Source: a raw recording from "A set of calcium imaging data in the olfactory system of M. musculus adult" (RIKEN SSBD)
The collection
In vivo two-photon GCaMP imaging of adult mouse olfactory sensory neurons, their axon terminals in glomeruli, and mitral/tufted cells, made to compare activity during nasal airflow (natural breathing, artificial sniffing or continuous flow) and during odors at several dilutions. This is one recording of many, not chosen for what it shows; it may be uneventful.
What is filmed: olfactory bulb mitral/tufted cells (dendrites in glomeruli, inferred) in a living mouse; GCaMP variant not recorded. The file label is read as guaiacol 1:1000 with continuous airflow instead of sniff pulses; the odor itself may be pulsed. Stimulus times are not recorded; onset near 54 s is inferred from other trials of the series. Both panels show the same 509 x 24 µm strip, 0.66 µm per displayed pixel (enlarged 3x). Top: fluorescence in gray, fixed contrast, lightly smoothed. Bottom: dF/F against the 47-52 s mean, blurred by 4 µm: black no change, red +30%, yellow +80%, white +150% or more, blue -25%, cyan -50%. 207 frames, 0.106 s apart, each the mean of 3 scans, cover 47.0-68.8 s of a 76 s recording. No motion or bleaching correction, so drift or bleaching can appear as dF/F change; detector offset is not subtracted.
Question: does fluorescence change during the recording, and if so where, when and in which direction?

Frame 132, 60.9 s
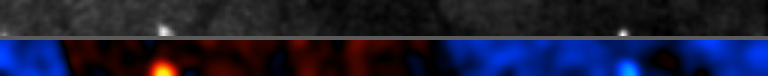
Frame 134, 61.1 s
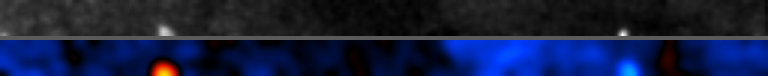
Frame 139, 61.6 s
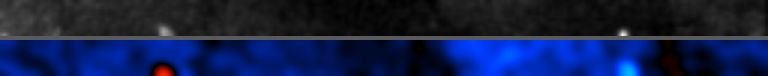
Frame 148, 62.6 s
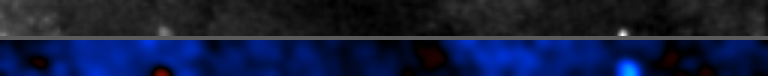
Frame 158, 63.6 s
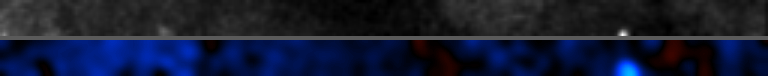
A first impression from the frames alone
Patch-specific undershoot after the train, with crossed recovery order. Seen: after 60.9 s the leading patch sinks to about -20% and is mostly recovered by 63.6 s, whereas the patch beside the far end goes only to -10 to -15% but stays low until about 68.4 s, with a sharp border to its neighbour. The notes report that alignment leaves these deficits in place and that acetophenone does not leave the second patch low. Inference: inhibition, afterhyperpolarization or spent sensory drive may leave a seconds-long, odor-specific trace in output cells. Light absorption by a local rise in blood volume is an alternative the notes did not test.

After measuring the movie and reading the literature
Glomeruli dim after odor, recovering at different speeds
In one mouse's olfactory bulb, patches of output-cell dendrites fell below their resting calcium signal after guaiacol: in both continuous-airflow trials one patch dipped deeply and mostly recovered within about three seconds, while another dipped less but was still low seconds later, and that second patch did not stay low after acetophenone.

Nothing here tests the cause: there is no odorless trial, no vessel or calcium-insensitive channel and no second odor pulse, and odor is confounded with trial order and dilution. What can be tested is whether two patches of mitral/tufted dendrites really fall below rest after guaiacol, and whether the deeper dip recovers first.

They do. After alignment the leading patch bottoms at -25% at 61.5 s and recovers with a time constant of 1.5 s. The second patch falls to about -15%, relaxes with a fitted constant of about 11 s, and is still 8-10% low when the clip ends. The traces cross near 63 s. Time constants and crossing survive splitting the strip and changing the assumed detector offset; the depths do not, so time course is the firmer comparison. The first reader underestimated the leading dip and implied a recovery by 68.4 s that did not occur.

The crossed order appears in both continuous guaiacol trials. The second patch is low late in three of three guaiacol trials and raised in three of three acetophenone trials. The leading dip occurs with both odors, in all six movies, although in the periodic ones it exceeds the pre-odor cycle trough by only about 11 points.

Several measurements speak against a clean two-patch, guaiacol-specific story. The weakly driven far-left patch also stays 5-8% low after either odor, and dividing by it halves the late second-patch deficit in the main movie, though not in the sister trial. In the periodic guaiacol trial the middle zone stays almost as low as the second patch. The field also shifts about 2 µm and one bright cell stays dim, although the slow dip is larger in the trial that hardly moves.

The best reading, at about 70%, is neural: calcium drops below its tonic level for a time that differs between glomeruli. Depth does not follow response size, which fits poorly with blood-volume absorption, but absorption remains uncontrolled. The leading patch is the most airflow-modulated, so its brief dip may be lost airflow or spontaneous drive; that is inference. Its cells stay excitable: in the periodic guaiacol trial it goes from -34% to +65% within about a second.

The source paper was not available. Post-odor suppression of odor-activated mitral/tufted glomeruli, odor-specific and lasting seconds, is already reported (PMC13066794), and airflow-dependent basal activity is known (PMC13116878). What may be left is the crossed recovery order between neighboring glomeruli, from one field in one recording series: a modest new case of a known kind.

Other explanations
1. Blood-volume absorption (about 12% as main cause). For: seconds-long, can be glomerulus-local, never controlled for. Against: not proportional to activation; the second patch is strongly driven by acetophenone (train 0.76-1.04) and then brightens; the leading patch swings to +65% about 1 s after its trough in 112. A contribution to the slow dip is not excluded.

2. Motion or focus shift (about 7% for the slow patch). For: 2-4 px shift and persistently dimmer bright cell in 110 and 109. Axial shift cannot be corrected. Against: alignment leaves the values; the deficit is larger in 112, which moves about 1 px; the second patch partly relaxes while the shift does not.

3. Field drift or bleaching (about 5-10% as a contribution to the late deficit). For: the far-left patch stays low in all movies. Against: flat before odor, leading patch recovers, gap rises slightly, second patch positive in acetophenone. Order effects between trials cannot be excluded.

4. Neural mechanisms these data cannot separate: receptor-neuron fatigue or post-odor silence, granule or periglomerular inhibition, intrinsic afterhyperpolarization, cortical feedback.

5. Lingering odor or residual excitation could raise the second patch after acetophenone and mask a dip there (about 30%, inference).

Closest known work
NEAREST: PMC13066794 (opened, passages only): two-photon GCaMP6f of mouse M/T glomerular dendrites, 5 s odors including acetophenone. Same: ON-responding glomeruli are suppressed after offset; patterns are odor-specific and last seconds; mechanism left open. Differs: population vectors and decoding over many glomeruli, no controlled airflow described in the passages read, no guaiacol among the odors read there (eugenol is related). Left as possibly new: recovery order crossing between two neighboring glomeruli. I did not see this comparison in the passages read.

PMC13116878 (opened, passages): basal glomerular activity is inhomogeneous and partly airflow-driven, which supplies the tonic level needed for an undershoot. No post-odor dip was seen in the passages read.

PMC4585128 (not opened, abstract): M/T habituation after 30 s of odor, compared with peripheral input.
PMC5719977 (not opened, abstract): history-dependent mitral cell odor responses.
PMC4463813 (not opened): mitral cell afterhyperpolarization; candidate mechanism only.

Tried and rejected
- Motion as the cause of the slow dip: unlikely after alignment and trial 112; axial shift not testable.
- Simple field-wide bleaching: does not fit the leading recovery and the raised second patch in acetophenone. A smaller drift component is not rejected, since the far-left patch stays low.
- Undershoot proportional to response size: not supported.
- A unique two-patch effect: rejected; other driven patches dip too.
- Odor specificity of the leading dip: rejected; present with both odors.
- Averaging or display as the cause: three-scan averaging, 4 um blur and display gamma cannot make a seconds-long sign difference between patches; the 47-52 s baseline choice moves all values of a patch together and pre-odor blocks stay within +/-0.035. The un-subtracted detector offset does change depths, but not tau or crossing. The 68.8 s cut hides the end of the slow recovery.
- Stronger airflow-locked responses in the leading patch after odor in both periodic trials (cycle amplitude 0.42 to 0.73 and 0.32 to 0.66): not pursued; lingering odor could explain them.

